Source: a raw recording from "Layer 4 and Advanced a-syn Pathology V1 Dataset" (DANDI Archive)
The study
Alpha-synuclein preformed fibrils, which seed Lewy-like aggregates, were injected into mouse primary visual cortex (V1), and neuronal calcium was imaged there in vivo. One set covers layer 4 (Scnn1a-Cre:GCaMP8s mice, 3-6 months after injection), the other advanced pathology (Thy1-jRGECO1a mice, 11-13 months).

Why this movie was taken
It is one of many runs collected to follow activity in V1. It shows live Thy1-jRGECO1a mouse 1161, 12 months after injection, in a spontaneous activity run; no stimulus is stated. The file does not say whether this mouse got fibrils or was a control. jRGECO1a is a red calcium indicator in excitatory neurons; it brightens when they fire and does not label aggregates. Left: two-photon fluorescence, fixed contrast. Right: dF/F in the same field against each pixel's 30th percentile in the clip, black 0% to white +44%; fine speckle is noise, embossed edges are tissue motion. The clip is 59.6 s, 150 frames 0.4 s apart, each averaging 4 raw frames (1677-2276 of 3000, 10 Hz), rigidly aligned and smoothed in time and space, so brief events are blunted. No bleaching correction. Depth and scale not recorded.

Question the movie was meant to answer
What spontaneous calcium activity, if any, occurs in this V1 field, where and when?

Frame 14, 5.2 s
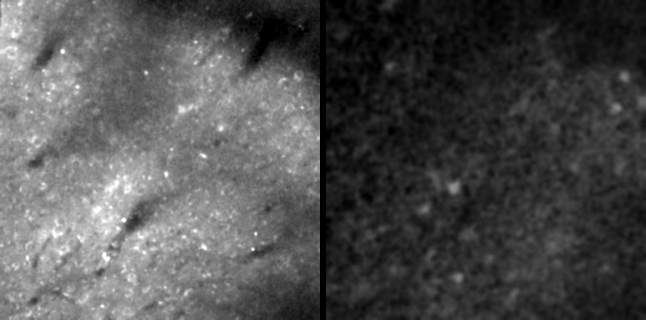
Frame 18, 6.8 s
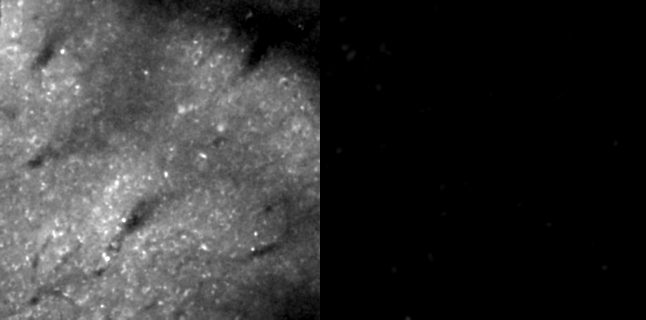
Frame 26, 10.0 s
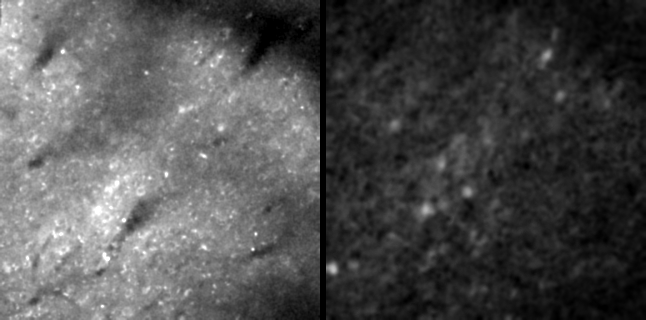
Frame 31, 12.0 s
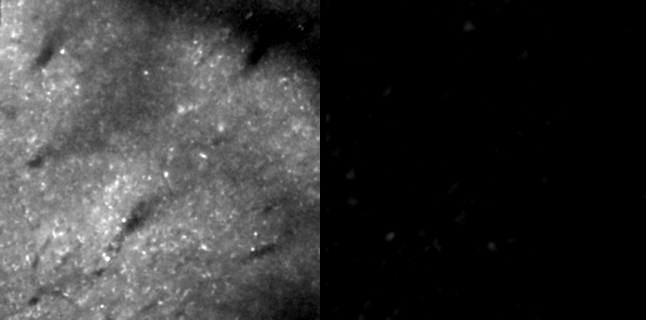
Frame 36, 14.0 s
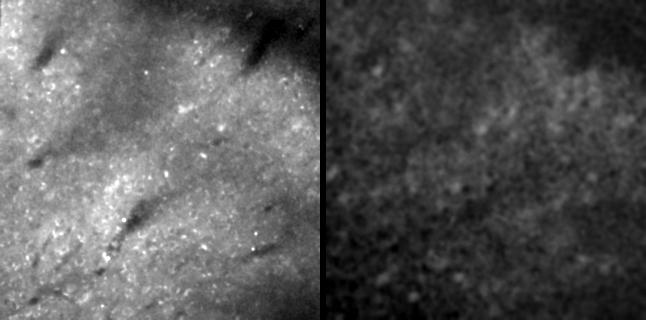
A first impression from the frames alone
Shared bouts tend to start on the corner side and end on the opposite side, a possible direction of spread. Seen: when the field climbs out of a low, jRGECO1a signal is first or strongest on the right or corner side (4.8, 13.6, 22.0, 57.6 s; the notes add 8.0, 23.2 and 52.0 s). When it falls, the last signal is often on the left or lower left (11.6, 18.0, 20.4, 25.6, 40.4, 47.6-48.0 s). At 48.0 s about half the field is lit and the other half is at the display floor. The notes treat these as separate asymmetries. Together they suggest a repeated lag of some hundreds of milliseconds across the field. Exceptions are 44.0 s and partly 27.2 s, when the fading signal stays on the right. Established: slow cortical activity in mice can travel as waves. Inference: shared input or recurrent activity sweeps across this field. Alternatives are a slow tilt of the tissue, regional haemodynamic absorption, or regional differences in clearance or reference level.

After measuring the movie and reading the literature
Apparent sideways wave may be scan timing
In this brain recording the right side brightens and dims on average about a tenth of a second or more before the left, but a delay of the same sign appears in all six recordings examined from four mice and averages about the time of one microscope scan, so scan timing is a likelier main cause than a travelling wave, although the scan direction is not documented.

The decisive test cannot be run here: the record does not state the scan axis, and neither raw 10 Hz frames nor a rotated scan is available. The cause below is therefore inferred.

What is seen: in the main movie the right side leads the left on average, by 108 ms [57,152] between side means, with no vertical lag (4 ms [-44,33]). Left is later in 11/15 rises and 13/16 falls. The frames the reader named have the sign described, exceptions included.

What it probably is: the mean slope has the same sign in 6 of 6 movies from four mice, though only 1 of 6, the main one, is significant alone. Pooled, it is -99+-21 ms across the width and 4+-21 ms down the height; over mice, -90+-23. One frame at 10 Hz lasts 100 ms. In a raster scan the side scanned last samples a shared signal later in real time, and so seems to lead on rises and falls alike. A horizontal slow axis would follow if the matnwb array is read transposed, and noise anisotropy weakly agrees in six of six. I put this at 70%.

What speaks against it: the main slope is -184+-44 ms. It is -242 then -111 in the two halves, and -286 on rising against -37 on falling samples, where a pure scan delay should be constant. After a 100 ms correction 52 ms remains (p 0.015, uncorrected), with rises at 9/15 and falls at 11/16. The five other movies alone give -73+-24 and scarcely separate 100 from 33 ms. Two have most rises the other way (4/13 and 6/16). Movie 593 has a vertical lag, 171+-83 ms, that this does not explain. Genuine spread in this field stays possible; its excess repeats in 0 of 5 other movies.

What scan delay does not explain: the striking frames. Their left-right differences, 1-6%, exceed the 0.03-1.15% predicted, and reproduce in disjoint pixels (r 1.00). They are regional differences whose neural, haemodynamic or focal origin is untested; sharpness falls as the field brightens (r -0.90).

Processing: sequential acquisition in the raw data could itself produce the lag. Averaging four frames and 1-2-1 smoothing act alike on every pixel, so they blur timing without adding a gradient (inference). The right panel's floor, 31% of values, exaggerates dark halves. The clip is 600 of 3000 frames, so the excess may be particular to it.

Coherent V1 neuropil is known (PMC5519560). Nothing biological is left as new.

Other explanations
1) Genuine directional spread in this field, alone or added to scan delay: about 20%. For: 52 ms residual, p 0.015; main slope larger than a frame time. Against: one of six movies, uncorrected; rises fall to 9/15; no residual in 0/5 others.
2) Regional amplitude or time-course differences without propagation: very likely present besides any lag. L-R differences reproduce in disjoint pixel checkerboards (r 1.00 in main, 0.90-1.00 elsewhere), so are not shot noise, and in the named frames (1-6%) they exceed the scan prediction (0.03-1.15%). They could also bias the lag estimate. Neural, haemodynamic and axial-motion causes are not separable.
3) Tissue tilt or focus change: not excluded. In-plane residual shift is about 0.2 px with |r|<=0.22 to the field signal, but sharpness falls as the field brightens (r -0.90), which haze or defocus would give. Bright puncta brighten less than tissue (gain 0.56, 0.75), again compatible with haze.
4) Display clipping: 31% of right-panel values are at floor, exaggerating dark/lit halves; the mean lag is in the left panel too, so clipping is not its source.
5) Shot noise: rejected for L-R differences.

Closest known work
Nearest opened: PMC5519560 (passages): two-photon neuropil in mouse V1 at 7-10 Hz is highly coherent (r about 0.82 anaesthetised, 0.67 awake) and weakens gently with distance. Same: coherent neuropil with mild regional difference. Differs: OGB/GCaMP6s, visual stimulation, no lag map in the passages read. What is left as new: nothing biological is established; only the measured, scan-sized lag in this dataset.
PMC8643497 (passages): fibril-seeded mice at 10 Hz; S1 layer 2/3 cells, striatal seeding, no wave analysis in the passages read.
PMC7835516 (passages): rat widefield burst-suppression waves cross cortex usually within 100 ms from variable foci; brief lags are biologically possible, but rat, whole cortex, variable direction.
PMC8632658 (passages): states that cortical activity propagates as waves; barrel cortex.
PMC13289718 (not opened; opening seen): rolling-shutter effect in point scanning, for motion distortion, not calcium lag.

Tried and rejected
Line-noise test: ratios 0.95-1.04, uninformative. Motion shear: inconclusive. Mid-crossing lags: SD 131-316 ms on main's edges, noisy, hence the calibrated regression. Window lags in 552 reproduce poorly between pixel halves (r 0.49). Split by half, rise and fall: noisy and inconsistent, reported against my reading. Searches for a scan-delay wave artefact in calcium imaging and for MatNWB dimension order found nothing direct.

